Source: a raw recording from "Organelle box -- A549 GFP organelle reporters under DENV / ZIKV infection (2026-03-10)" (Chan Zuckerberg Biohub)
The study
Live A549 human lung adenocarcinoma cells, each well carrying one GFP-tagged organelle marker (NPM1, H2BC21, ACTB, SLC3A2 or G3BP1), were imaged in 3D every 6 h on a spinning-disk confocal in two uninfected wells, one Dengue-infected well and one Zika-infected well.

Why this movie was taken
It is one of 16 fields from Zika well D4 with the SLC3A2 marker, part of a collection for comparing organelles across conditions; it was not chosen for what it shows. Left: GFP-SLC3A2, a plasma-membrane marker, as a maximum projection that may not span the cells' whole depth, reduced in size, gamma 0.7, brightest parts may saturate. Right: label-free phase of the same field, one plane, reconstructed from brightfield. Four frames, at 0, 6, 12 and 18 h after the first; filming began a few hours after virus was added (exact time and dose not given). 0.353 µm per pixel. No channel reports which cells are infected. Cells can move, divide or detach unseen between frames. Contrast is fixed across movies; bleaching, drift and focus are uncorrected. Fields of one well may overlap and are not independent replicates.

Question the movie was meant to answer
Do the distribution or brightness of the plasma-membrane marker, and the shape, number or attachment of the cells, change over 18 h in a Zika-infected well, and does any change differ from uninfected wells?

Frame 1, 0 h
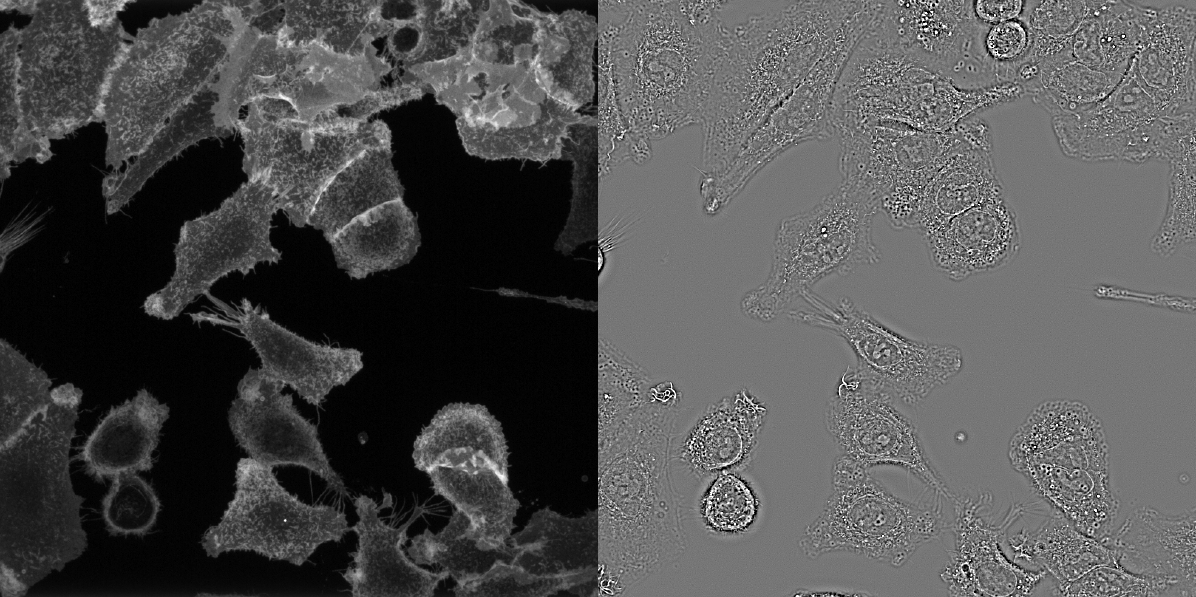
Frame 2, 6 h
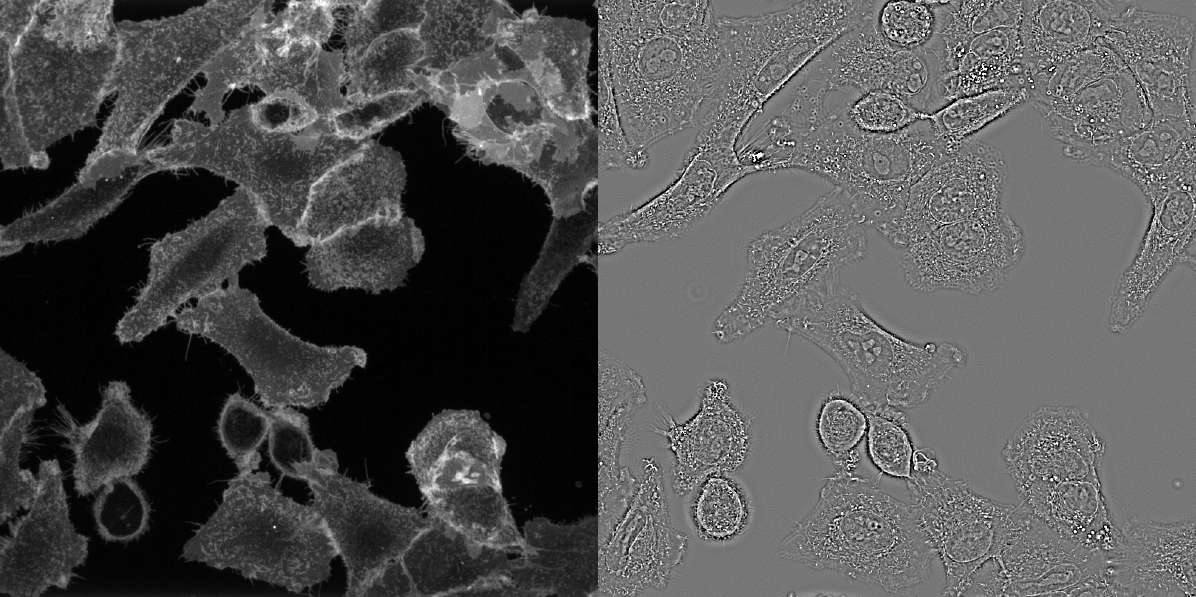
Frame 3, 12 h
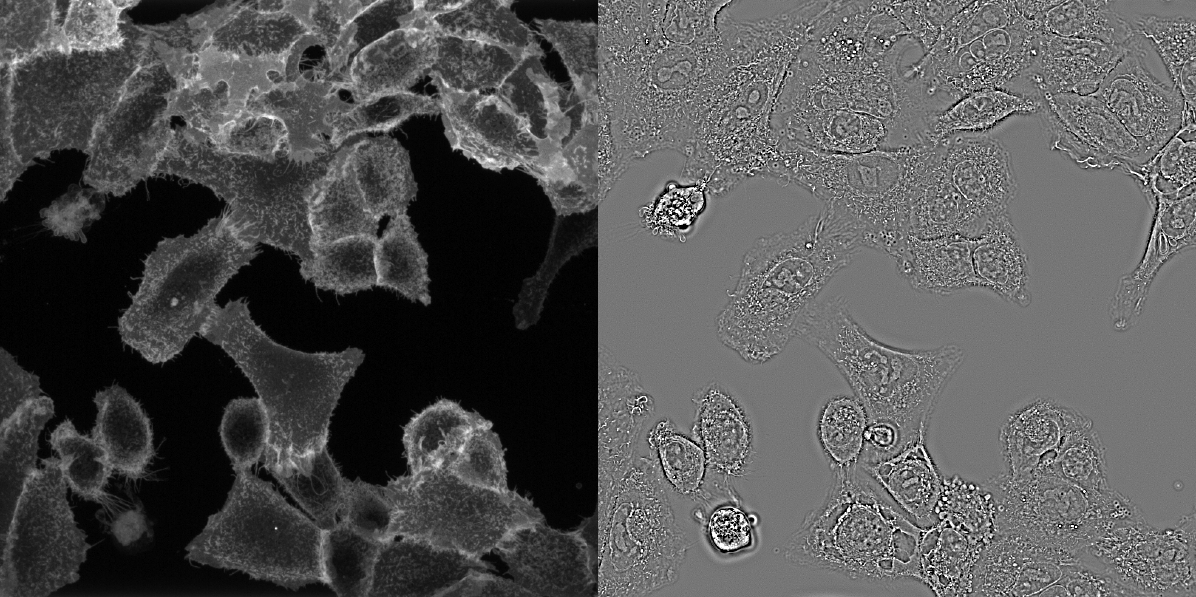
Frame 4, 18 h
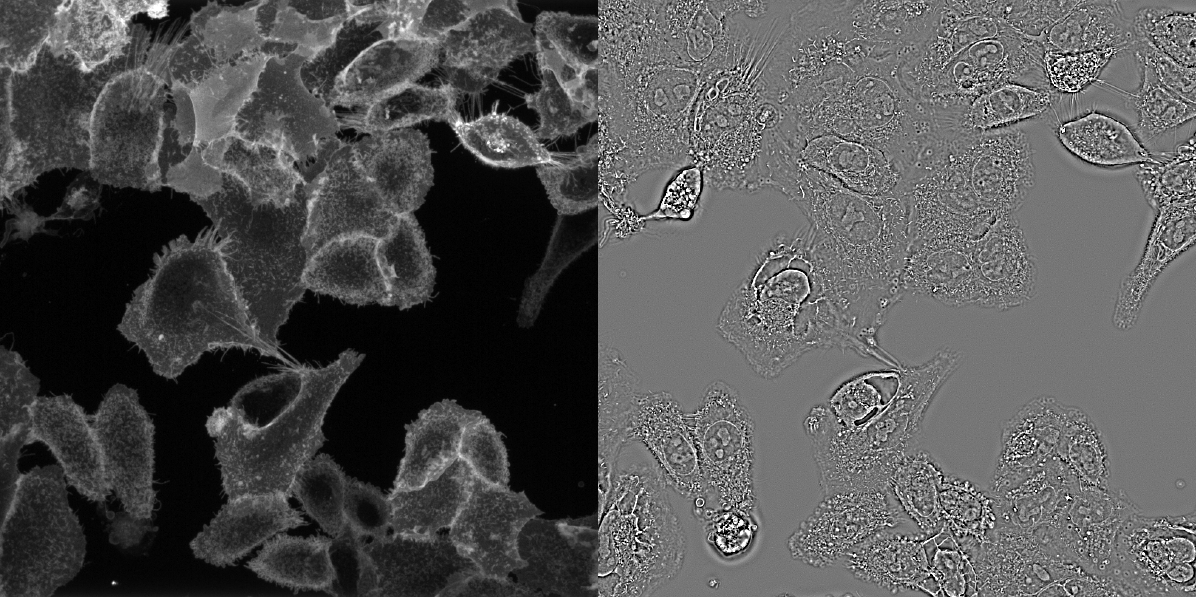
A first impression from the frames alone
Clear perinuclear crescents without an SLC3A2 rim appear late and become more widespread. A clear crescent along one nuclear region at 12 h is followed by crescents or sharp perinuclear contours in several cells at 18 h. In the upper neighbour a granular mass lies on the other side of the nucleus. SLC3A2 continues over the crescents without outlining them, so they are probably not surface-derived vacuoles. Dilated ER beside a perinuclear replication zone would fit known Zika biology. The comparison uninfected fields showed nothing comparable and their strong-phase-contrast area fell while it rose here. No channel marks ER or infection, and a single phase plane can exaggerate a nuclear or cell edge.

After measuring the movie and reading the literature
Large clear vacuoles wrap nuclei in Zika-well cells
By 18 h, some cells in all four Zika-well fields examined contain large clear compartments pressed around the nucleus; the four uninfected fields and one Dengue field showed no unambiguous case, which fits the vacuoles already described for Zika virus but does not prove the virus made them.

What could not be tested comes first: no channel shows infection or ER, only one Zika well was filmed, and my automated detectors failed on visible positives. The virus cause and ER identity are therefore inferred.

What is seen is clear. Some A549 cells in the Zika well develop large sharply bounded compartments around the nucleus, with thin septa, in hand outlines up to 60-80 µm². In this movie they appear at 12 h in two lower cells. At 18 h they fill the upper tethered neighbour, which was void-free at 0, 6 and 12 h, a rounded cell below, and at least one lower-edge cell.

In shuffled tiles from nine fields, 11 were unambiguous: all at 18 h in the Zika well, from 4 of 4 Zika fields, against 0 of 45 non-Zika tiles at 18 h and 0 of 81 at 0 h. Nine borderline tiles were spread over all conditions, and scoring was only partly blind. A later look at 12 h found no unambiguous case in the four uninfected fields. Three folder identities rest on list order. Three apparently identical cells passed from void-free at 12 h to vacuolated at 18 h while still spread.

In 5 of 5 outlined voids GFP rises from inside through rim to outside, so SLC3A2 does not outline them. This argues only weakly against a surface origin: the image is a maximum projection, and surface-derived vacuoles may lose the marker. Phase texture in voids overlaps that of some cytoplasm in small boxes, though each outlined void is smoother than its own rim.

The best explanation is Zika-associated vacuolation, probably of swollen ER. Endolysosomal vacuoles, stress peculiar to this well, and cell overlap in the rounded cell remain possible. No Zika-versus-Dengue difference is claimed from one Dengue field.

The biology is known. The nearest paper I opened reports paraptosis-like vacuolation in Zika-infected myoblasts; a review and a neural progenitor study describe ER-derived vacuoles and cite Monel et al. 2017, which I could not open. In A549, Zika replication vesicles gather on one side of the nucleus, which could match the granular mass seen in one cell. What remains is a further cell type seen label-free. ER and viral antigen stains, more wells and shorter intervals would decide origin, cause and reversal.

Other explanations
1. Cell overlap or wedging of one cell into another (about 10% for the whole pattern). For: the rounded 18 h cell sits in a notch with GFP round it. Against: its voids lie inside that edge, and spread cells also have voids.
2. Macropinosomes or endolysosomal vacuoles lacking SLC3A2 (about 20%; a rival to ER origin that can still be virus-driven). No marker tests it, and the missing rim does not exclude it.
3. Stress or handling specific to well D4, unrelated to virus (about 12%). Not testable with one Zika well.
4. Focus or reconstruction artefact (under 5%). Controls imaged in the same way show nuclear contours and border lines but no septate lumens at 12 or 18 h.
5. Generic pre-death vacuolation. One Dengue 18 h cell is heavily vesiculated with small refractile vesicles, so severe vesiculation is not unique to the Zika well.

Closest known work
Nearest opened: PMC7508361 (passages): Zika-infected human myoblasts show paraptosis-like cytoplasmic vacuolation with ER changes by EM. Same: vacuolated cytoplasm after Zika. Differs: primary muscle cells, infection measured, EM at 48 h.
PMC6971992 (passages): review stating that time-lapse and EM showed extensive ER-derived vacuoles in Zika-infected cells, citing Monel et al. 2017.
PMC9555206 (passages): vacuoles in Zika-infected neural progenitors; says Monel used HeLa, fibroblasts and astrocytes.
PMC13288479 (passages): in Zika-infected A549, replication vesicles cluster on one side of the nucleus; resembles the granular mass, not the voids.
PMC10754076 (passages): Zika concentrates ER in a perinuclear compartment in HeLa cells.
PMC8265652 (opened): Zika and unfolded protein response in A549; no match for vacuol/dilat/swollen.
Not opened: Monel et al. 2017, PMC5470047, not in the open collection.
Left as new: at most a label-free live series in A549 with a surface marker.

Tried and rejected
Three automated detectors of flat rimmed pockets gave no usable count: filtered counts were zero even in visible positives, so they do not support absence anywhere. Borderline tiles in all conditions, including 2 in Zika fields at 0 h, count against a perfectly clean difference. The first reader's strong-phase-contrast area claim was not retested. A Zika-versus-Dengue difference is not claimed (one Dengue field). Whether the increase from 12 to 18 h is a rise per cell was not measured: cells were not counted. 
Projection and excerpting: GFP is a maximum projection, so surface signal above or below a void could hide a rim or make marker seem to continue across it; that part of the claim could be produced by projection. Phase is one plane, not a projection; it could hide or reveal voids with focus and distort their areas, but septate lumens are unlikely to come from it. With 4 frames, 6 h apart, onset and reversal can only be bracketed.

